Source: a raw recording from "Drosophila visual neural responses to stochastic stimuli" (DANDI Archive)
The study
The authors altered ion channel expression in single cell types of the fly motion-detection circuit and imaged living flies viewing visual stimuli, to ask how input timing relates to speed tuning. T4 (light edges) and T5 (dark edges) are direction-selective; T4 receives excitation from Mi1 and Tm3 and inhibition from Mi4 and CT1.

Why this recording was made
It is one of many, here a genetic control by its label (female, Mi1 driver, no manipulation). Two-photon imaging (930 nm) of T4 and T5 in the optic lobe with GCaMP6f, brighter when calcium rises. Left: fluorescence, fixed contrast. Right: dF/F against each pixel's 25th percentile in this clip, black -45.3% to white +570.7%, dim pixels damped. The clip covers 0 to 59.69 s in 195 frames, about 0.31 s apart, each averaging 4 raw frames (first 780 of 11199), so faster changes are blurred. Times assume 13 Hz; the series header says 3 Hz, taken to be an error. Smoothed 1 px, enlarged 2x; scale and orientation unknown. Frames appear already motion-corrected, so black margins and jumps can occur. Stripes or uniform flicker are probably stray stimulus light. The stimulus shown and its times are not stored; the clip was not chosen for its content and may be uneventful.

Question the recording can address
Does T4 and T5 calcium signal change during this minute, and if so where and when?

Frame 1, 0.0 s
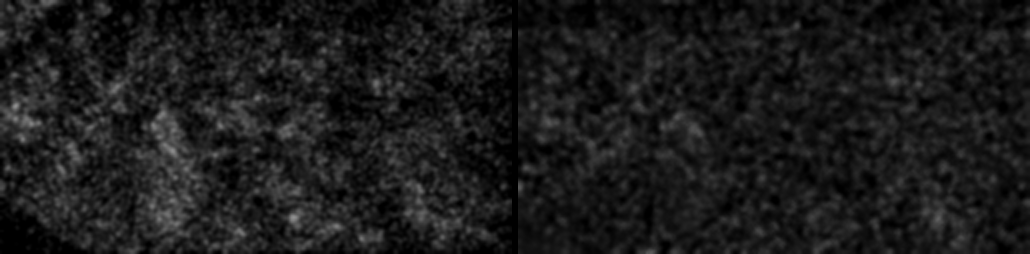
T4 and T5 neurons compute the direction of local motion in the fly's optic lobe. T4 dendrites in the medulla compare light-edge signals from neighbouring points in visual space, combining Mi1 and Tm3 excitation with delayed or offset inhibition from Mi4 and CT1; T5 does the equivalent for dark edges in the lobula. Both send axons to the lobula plate, where four layers each collect one preferred direction. Depolarisation opens voltage-gated calcium channels, and GCaMP6f reports the calcium that enters, so brightness tracks activity with a lag of a fraction of a second. The study asks whether input timing sets speed tuning; by its label this fly carries the Mi1 driver without a manipulation, so its Mi1 timing should be normal.

At the start the T4/T5 population is mostly quiet. GCaMP6f fluorescence is dim and patchy, probably reflecting dense neurites at resting calcium, with an elongated patch of neuropil standing out. The dF/F is near baseline almost everywhere; slight elevations in part of that patch and in one distant patch could be weak activity, but barely exceed the photon noise. The enlarged region holds only grain-like fluctuation, with no coherent terminal active. Which neuropil or layer is in view cannot be told from this frame.

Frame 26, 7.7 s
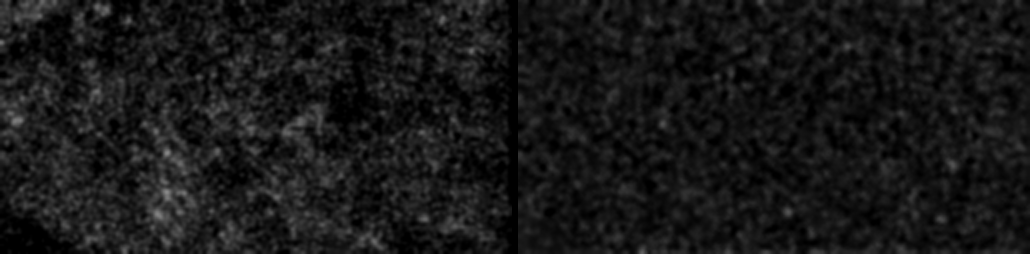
The T4/T5 population stays mostly quiet over these eight seconds, with no travelling or layer-wide calcium response. In the first second a few small sites near one side of the tissue and a short neurite beside the elongated patch rise weakly, and most have faded by about 1.2 s. They could be the tail of activity that began before the clip, or neurites passing through focus as the brain settles.

The dF/F is also slightly raised across much of the tissue at first, then sinks to a uniform low level by about 7 s. The fall is larger where the tissue holds more indicator, so fading stray light cannot explain all of it; a slow fall in resting calcium, settling of the tissue or bleaching are possible. Direction-selective cells answering a moving edge would be expected to brighten in discrete terminals or one layer, so this diffuse decline is not a motion response.

A short oblique structure near the middle of the neuropil stays brighter than its surroundings from about 2.5 s without a matching dF/F rise, so it is probably a neurite rich in indicator and not active here.

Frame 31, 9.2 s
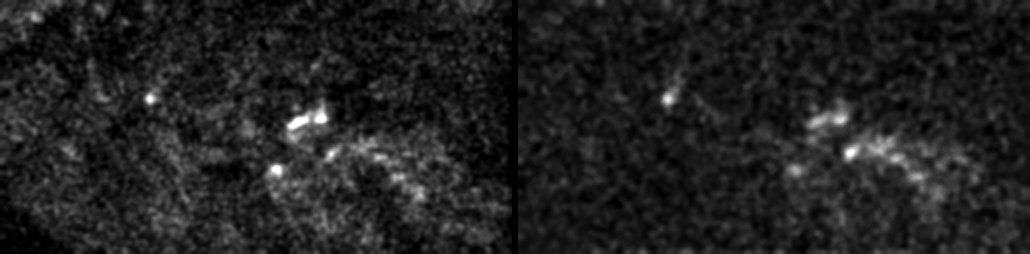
T4/T5 neurites now produce the first clear calcium transients of the clip, probably because a visual stimulus has reached their receptive fields. The cells are still quiet at 8.3 s. Faint rises appear in two widely separated places at 8.6 s, one compact site flares at 8.9 s, and by 9.2 s that site has dimmed while a beaded chain of neurites beside it and several isolated spots are bright.

The leading activity shifts along the tissue over about 0.6 s. Because T4/T5 arrays are retinotopic, neighbouring cells would be recruited in turn by a moving edge, although staggered response delays or separate local stimuli could look similar. The activity is discrete and most of the neuropil stays dark, which argues against stray light; brain movement alone is unlikely to explain such large dF/F rises. Neither the layer nor T4 versus T5 can be identified.

The oblique neurite I called inactive earlier now brightens, so it is responsive as well as indicator-rich.

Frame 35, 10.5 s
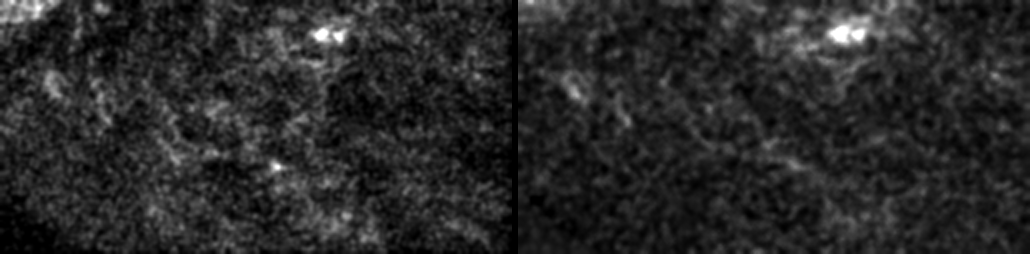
A wave of calcium crosses neighbouring T4/T5 neurites, most of them active for only about 0.6 s. The oblique neurite peaks at 9.5 s as the beaded chain fades; the branches next to it take over at 9.8 s, those beyond at 10.2 s, and by 10.5 s only a pair of sites at the far end is strongly active while most of the path behind has nearly returned to baseline. This stepwise march strengthens the idea of an edge sweeping across a retinotopic array. Depolarisation would spread through a single neurite in milliseconds, so slow conduction within one cell is unlikely. Tissue drift is also unlikely, because resting structures hold their places while activity moves much farther.

One compact site beside the path behaves differently. It flares with the first neurites, to a dF/F near 290% at 9.2 s, and is still well above baseline at 10.5 s, so it is driven or clears calcium for longer than its neighbours.

A second group, apart from the first, flares at 9.5 s, and a process beyond it peaks at 9.8 s before fading. It may belong to another layer or column set seeing the same stimulus. The rapid fall at most sites probably reflects closing calcium channels and calcium clearance once the edge has passed.

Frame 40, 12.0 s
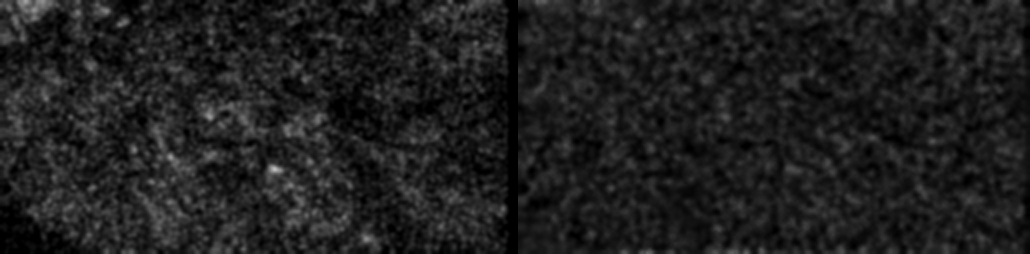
The wave of T4/T5 calcium runs off the edge of the imaged tissue, and most of the population returns to rest. The pair of sites that led at 10.5 s has mostly dimmed by 10.8 s, when neurites farther along, at the field's border, are strongly active. Border sites stay bright at 11.1 s, are nearly dark by 11.4 s and are quiet by 11.7 s. The tissue itself does not drift, so this last step continues the earlier march and fits an edge crossing a retinotopic array. Where the wave ended lies out of view.

A smaller, distant group stays weakly active until 11.1 s, with one process briefly strengthening, then fades by 11.7 s, so its cells follow a different time course, perhaps because their receptive fields lie elsewhere.

The episode lasted roughly 3 s, and its quick decay at most sites suggests that drive to these cells stopped and calcium was cleared. The exception is the compact site beside the path, which holds about three times its pre-response signal through 12.0 s. That is probably sustained drive or slow clearance in a responsive terminal or branch, although a small focus change cannot be excluded.

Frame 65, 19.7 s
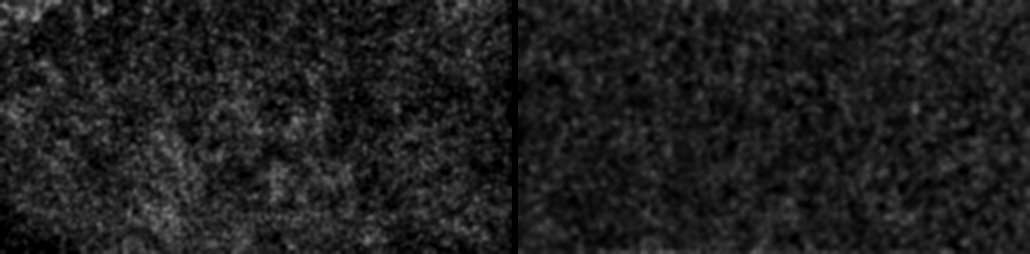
T4/T5 neurites respond a second time, now with a row of sites active together and for longer. Activity starts at 12.6 s in a short chain that includes the compact site left bright by the first wave. By 12.9 to 13.2 s a terminal-like site at the chain's far end, a process beyond it and a smaller group farther out have joined. The terminal-like site then stays above half its peak until about 15.4 s and the chain until about 15.1 s, with only brief dips, while the outer activity shifts partly along the tissue.

In the first wave a typical neurite was active for about 0.6 s, so this response is sustained and does not sweep. Prolonged drive along a line could mean these cells share a layer and are seeing a wide or slow pattern, or that they belong to a set with slower input or slower calcium clearance.

The terminal-like site and its neighbouring process decline last, over roughly a second, and the population is quiet from about 17 to 19.7 s. A faint glow spread evenly over bright and dim tissue alike remains above its level before 8 s. Such evenness suggests stray stimulus light and not calcium, so the screen was probably brighter now than before the first wave.

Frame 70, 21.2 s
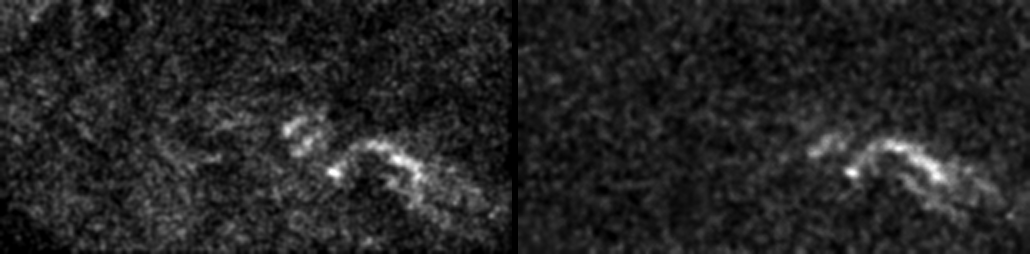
T4/T5 neurites respond a third time, recruiting a broad set of cells within about 0.6 s. The population stays quiet until 20.6 s. At 20.9 s a small outer cluster rises, in the part of the tissue where the first wave began, and a compact site nearer the middle is faintly raised. By 21.2 s a nearly continuous arch of neurites joins these places, a parallel branch is active below it, and a second group lights up toward the middle of the tissue. The outermost early site on the lower branch already looks dimmer, while the one at the arch's end persists.

The bulk of the activity therefore spreads from the outer cluster toward mid-tissue, along the course the first wave took, although the 0.3 s averaging blurs the order within the arch. An edge entering the same part of visual space would produce this. The arch probably follows a row of neighbouring retinotopic neurites, and the parallel branch could be another layer or cell row. The repeated silence between responses fits drive by separate stimuli.

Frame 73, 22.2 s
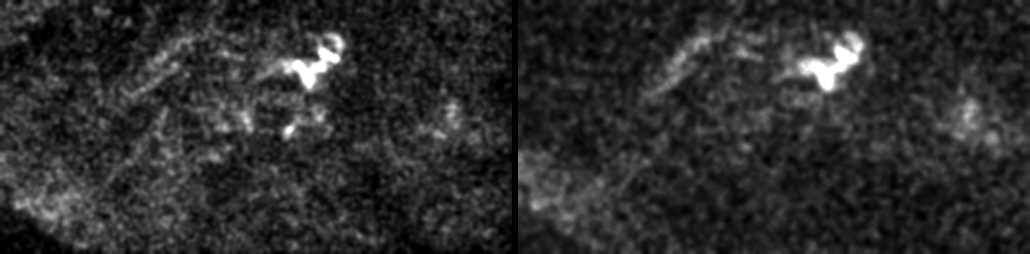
The third T4/T5 response travels, passing through at least two groups of neurites at once. The arch peaks at 21.2 s, weakens at 21.5 s and is nearly dark by 22.2 s, while activity beside it moves on and shrinks to a small patch. Meanwhile the mid-tissue group flares at 21.5 s as branched, swollen neurites. Its activity then shifts to branches on one side, which reach the top of the dF/F scale at 22.2 s as the first branches fade.

The course repeats that of the first wave: sites shared by the two responses are recruited in nearly the same order, about 12 s later. The arch and the swollen branches only partly coincide with the sites of the first wave, however, so some of the cells probably differ. One possibility is that edges of opposite contrast moved in the same direction, driving T4 once and T5 once. The two groups could be maps in different layers or neuropils, since one T4 or T5 cell carries calcium in both dendrites and lobula plate terminals, but separate cells could do the same.

From 21.8 s, thin oblique processes and a broad patch at the tissue border also rise. The processes are probably active neurites; the diffuse patch could be dense fine neurites or slight axial brain movement.

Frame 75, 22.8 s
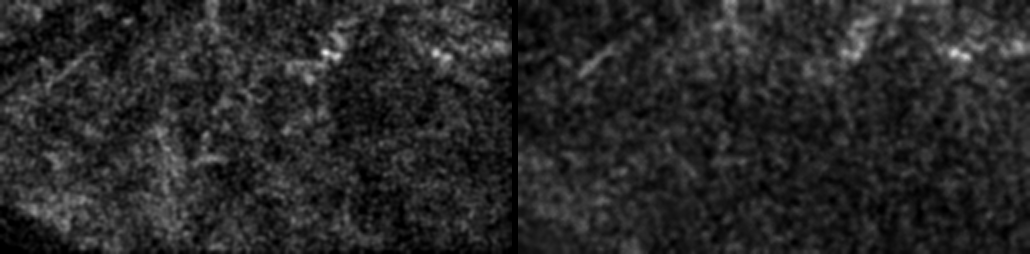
The third T4/T5 response is ending in its strongest group while neighbouring neurites are briefly recruited. The swollen branches that led at 22.2 s dim first, the curled branch beyond them is still bright at 22.5 s, and only a weak remnant is left at 22.8 s. This order extends the handover along the group, probably as an edge leaves successive receptive fields. The fast fall fits lost drive, calcium clearance and the indicator's own off-rate.

A more distant group keeps responding: its patch at 22.2 s becomes an oblique row of sites by 22.5 s, then activity narrows to two spots and a weaker site at the field's border. This is probably the same motion reaching other columns.

The earlier oblique processes fade, while a separate thin process, farther out, rises weakly at 22.8 s. The diffuse border patch loses its dF/F rise, which fits either a brief response of fine neurites or transient axial movement.

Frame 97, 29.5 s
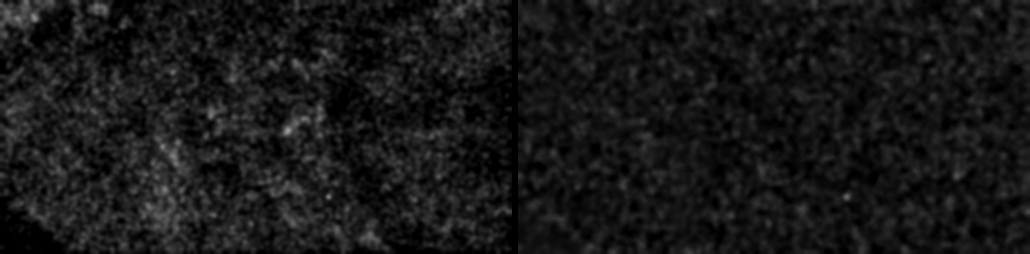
The T4/T5 population finishes its third response and falls silent. By 24.0 s the two active groups of 22.8 s have returned to baseline, and only a patch near the tissue border, just beyond the thin process that was rising then, remains weakly raised. This probably means the last cells in the sequence were driven later than the rest, as an edge leaving the field would do, although slow clearance in a nearby process is possible. A trace lasts to about 24.6 s; after that, no neurite or terminal responds through 29.5 s.

The faint glow over the whole field also sinks, from about 23 to 29 s, back to the level seen before the first wave. It falls by nearly the same amount in bright and dim tissue, so most of it is probably stray stimulus light, and the screen probably grew darker around the third response. If so, that response may have followed a dark edge, the stimulus T5 prefers.

The mid-tissue neurites remain faintly visible from resting indicator without a dF/F rise, so the silence reflects little calcium entry and not loss of the tissue from view. Either no stimulus is moving, or it moves in a non-preferred direction or outside these receptive fields. With no stimulus record, these cannot be separated.

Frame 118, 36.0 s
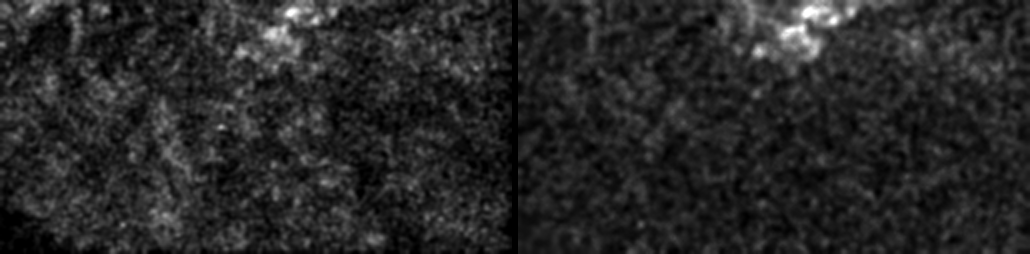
T4/T5 neurites respond a fourth time, after about eleven seconds of near-silence, and activity enters from the tissue border. No terminal or branch rises clearly through 35.4 s. From about 33.8 s a faint, even lift covers the field, which looks more like returning stray stimulus light than calcium. At 35.7 s a compact cluster cut by the border of the view is suddenly near the top of the dF/F scale, so calcium entered within about 0.3 s. By 36.0 s the activity has spread inward, as a larger cluster of swollen, branched neurites with smaller sites beside it.

The cluster probably belongs to a few neighbouring columns whose receptive fields a new stimulus has just reached, and its first members may lie outside the view. It starts where the first wave left the view.

Weaker rises in a thin process and a diffuse patch on opposite sides of the cluster could be early recruitment. However, the mid-tissue neurites have become indistinct and the thin process newly visible, so a small brain movement may contribute. Movement could hardly produce the cluster itself, because its dF/F is large beside a quiet neuropil.

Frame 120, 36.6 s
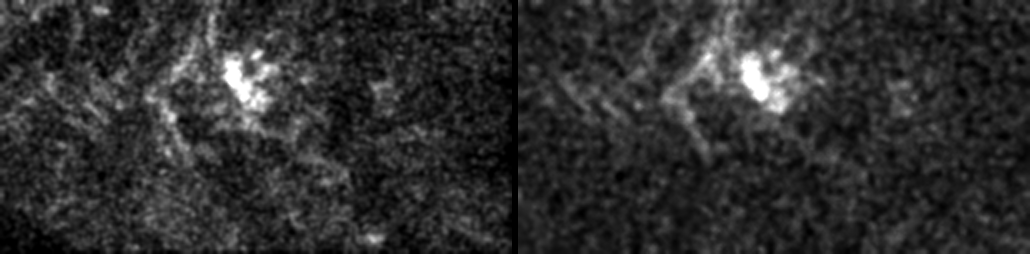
The fourth T4/T5 response travels: calcium activity moves inward from the tissue border through neighbouring neurites within about 0.6 s. The border cluster of 36.0 s gives way at 36.3 s to several separate swellings deeper in the tissue, and by 36.6 s the strongest activity fills one compact, elongated site at the top of the dF/F scale, with weaker branches trailing on the side the wave came from. Because a spot far from the group and a thin process beside it keep their places, the movement I considered at 36.0 s is an unlikely cause of this march. An edge driving successive retinotopic columns fits better. The course is the reverse of the first and third waves, so the edge probably moved the opposite way, which would favour cells of opposite preference.

A thin, kinked process beside the wave's path also brightens along much of its length by 36.6 s, with fainter oblique processes beyond it. These are probably active axons or branches, perhaps of the same cells, although a slight axial shift could contribute. Their connection to the swellings cannot be traced.

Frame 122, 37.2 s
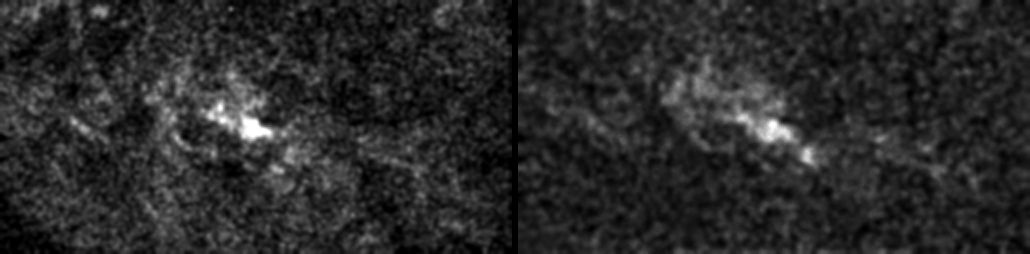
The fourth T4/T5 response broadens, then contracts as its leading edge moves deeper through the neurites. At 36.9 s the site that dominated 0.3 s earlier has mostly dimmed, while a broader mesh of branches is active and a compact swelling at its deep edge has become one of the strongest sites. By 37.2 s the mesh has largely faded, leaving an oblique row of swellings and a small site farther along. Sequential recruitment of neighbouring cells by a moving edge still fits, with the residual glow behind it probably reflecting calcium clearance and indicator decay.

The kinked process peaks at 36.9 s in two compact spots, then fades. It lies beside the wave's path, so it may belong to separate cells. Weak rises also appear in a thin process well beyond the row. A distant indicator-rich spot disappears, so slight axial movement may contribute to these fainter changes.

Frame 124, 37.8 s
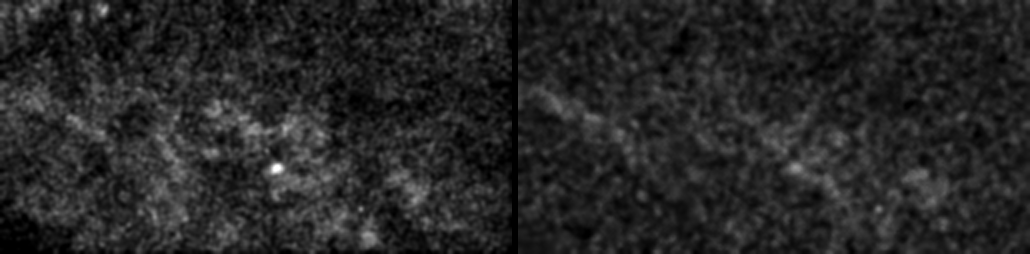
The fourth T4/T5 response collapses in its main group while its leading edge reaches the far side of the tissue. The oblique row of swellings loses most of its calcium signal by 37.5 s and is almost at baseline by 37.8 s. Drive to these cells has probably ended, with calcium clearance and GCaMP6f's own decay producing the fast fall, as after earlier responses.

As the row fades, a compact site just beyond it flares, reaching a dF/F near 300% at 37.5 s and remaining raised at 37.8 s. It is the site that flared in the first response and then stayed active into the second, so it is probably a responsive bouton or branch recruited as the wave arrives. Resting neurites elsewhere keep their appearance, which argues against a focus change as the cause.

Outer sites near the starting area of the first and third waves also rise, peaking about 37.5 s, and the activity lies farther out at 37.8 s, so the edge seems to end where those waves began. On the opposite side, a thin process well beyond the kinked one is raised along its length, perhaps an axon of other cells.

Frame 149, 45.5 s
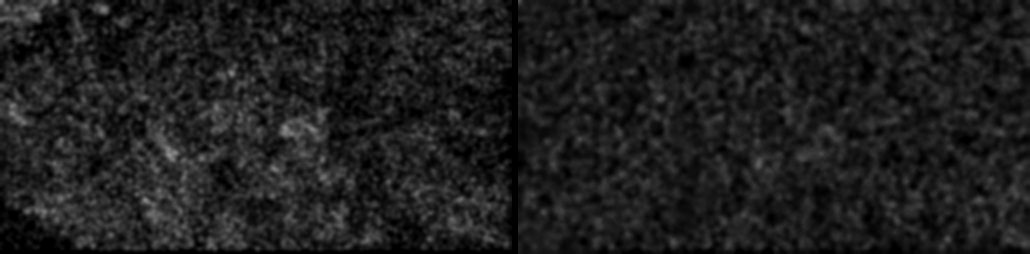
The T4/T5 population completes its fourth response and mostly returns to rest. The thin process and the outer patch, both still raised at 37.8 s, are near baseline by 39.1 s, so calcium has largely cleared there within about 1.3 s.

The compact site that flared at 37.5 s declines more slowly and is still raised at 39.1 s. A weak second rise follows: at 39.7 to 40.0 s this site, a diffuse part of the mid-tissue neuropil and the same thin process all lift slightly, and a short process near the tissue border brightens at 40.0 to 40.3 s. Everything except the compact site has faded by about 40.6 s. This small event has no travelling front and resembles a faint version of the sustained second response, perhaps weak drive to the same slow sites, although brief axial movement could bring thin processes into focus.

The compact site falls to its resting level by about 42 s, and the cells then stay quiet through 45.5 s, when a faint mid-tissue lift barely exceeds noise. The silence again resembles a gap between effective stimuli.

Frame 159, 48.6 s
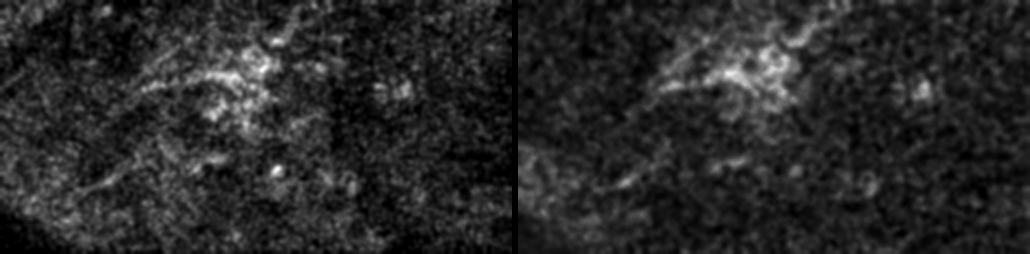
T4/T5 neurites respond a fifth time, and calcium activity again moves inward from the edge of the view. Weak activity comes first: a few thin processes and one mid-tissue branch rise slightly between 45.8 and 47.1 s, scattered and without clear spread. By 47.7 s a row of sites at the border is active, and at 48.0 s activity is strongest in a compact cluster there. By 48.6 s that cluster has dimmed and a branched mesh deeper in the tissue, quiet 0.6 s earlier, is strongly active. The inward course and many of the sites are those of the fourth response about 12 s before, so an edge moving the same way across the same retinotopic columns fits; the wave probably began in cells out of view. As with the first and third waves, an edge of the other contrast could explain the pairing.

A separate distant site and several oblique processes rise from 48.3 s, perhaps other columns or axons of active cells. By 48.6 s a broad patch at the tissue border, also seen in the third response, begins to lift, and the compact site beyond the mesh rises to a dF/F near 180%, so it is again responding.

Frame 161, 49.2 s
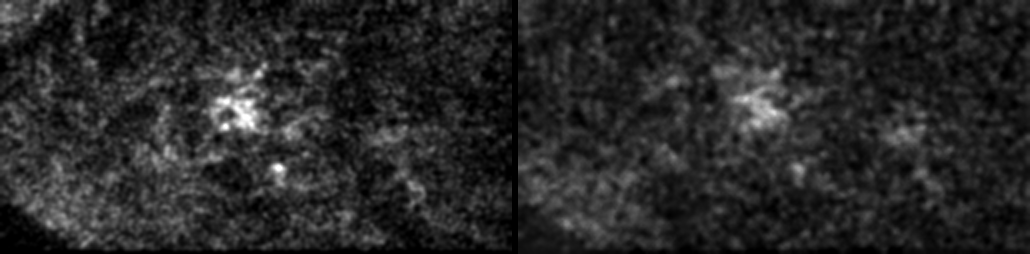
The fifth T4/T5 response peaks and begins to fall as its activity moves deeper through the neurites. The mesh of 48.6 s gives way at 48.9 s to a compact group of swollen branches at the top of the dF/F scale. By 49.2 s the branches on the side the wave came from have largely dimmed, leaving moderate activity in the deepest ones. Neighbouring cells entering and leaving an edge's path would produce this order. The compact site beyond the group keeps its place and stays well raised throughout, so sideways drift is an unlikely cause.

The broad patch at the tissue border is strongest at 48.9 s and weaker at 49.2 s, as it was when the third response peaked. Its return with two separate responses favours active fine neurites over chance brain movement.

The oblique processes fade over the same 0.6 s, probably because their drive has also ended. The distant site drops out at 48.9 s, and a weaker patch appears slightly deeper at 49.2 s. That is probably handover to other columns, although a slight axial shift could add to the gap.

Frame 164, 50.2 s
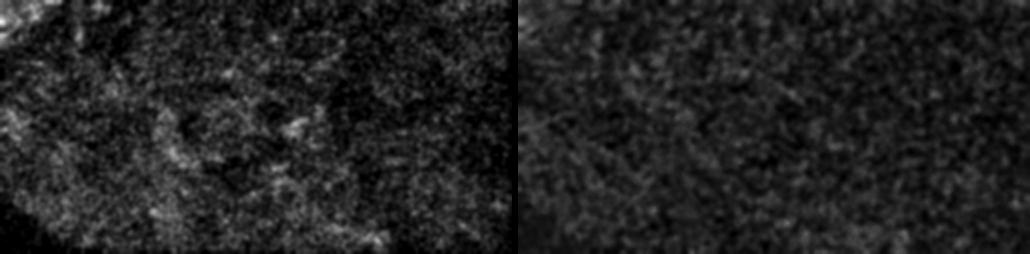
The fifth T4/T5 response ends, and the population returns to rest about 2 s after its strong onset near 47.7 s. The deepest branches of the main group lose most of their calcium signal by 49.5 s and are close to baseline by 49.8 s, so drive to them has probably stopped, with clearance and GCaMP6f's off-rate setting the fall. The distant patch outlasts them: it peaks at about 49.5 s, with a fainter trail beyond it, then disappears by 49.8 s. It lies near the starting area of the first and third waves, so the inward wave again seems to end where those began, with later recruitment of these columns.

The compact site beyond the main group falls smoothly, from a dF/F near 200% at 49.2 s to about 50% at 50.2 s, a slower decline than in most neurites and more like calcium clearing than a sudden loss of focus. Other neuropil stays visible without elevated dF/F, which supports real quiet.

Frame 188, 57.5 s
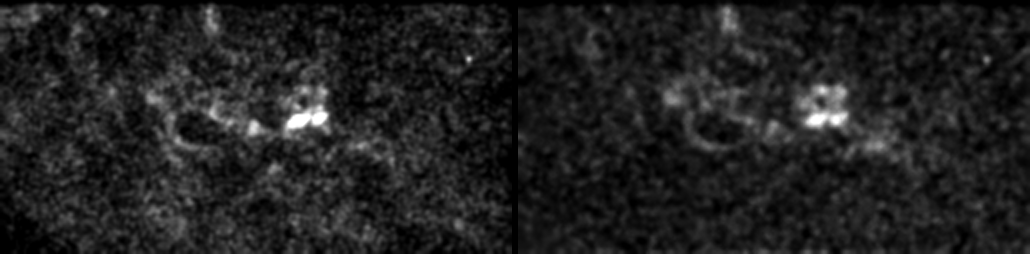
T4/T5 neurites respond a sixth time, after about six seconds of rest. Apart from faint thin processes that fade by about 51 s, no branch shows a coherent calcium rise until 56.6 s, although mid-tissue neuropil remains visible from resting indicator. At 56.9 s a small outer patch lifts. At 57.2 s activity fills neurites between it and mid-tissue, and the oblique neurite becomes the strongest site. By 57.5 s a compact ring of swellings is strongly active, its two brightest members near the top of the dF/F scale, while the outer patch dims.

Weaker activity at 57.5 s occupies a curved process and a beaded chain on one side, and a separate site near the tissue border. The swellings are probably boutons or branches of neighbouring cells.

Outer patch, oblique neurite, then mid-tissue is the order in which the first wave began, so the same kind of edge may have returned to these receptive fields. A narrow blank margin indicates a slight correction for brain movement, which may contribute to the weaker rises but hardly explains this sequence.

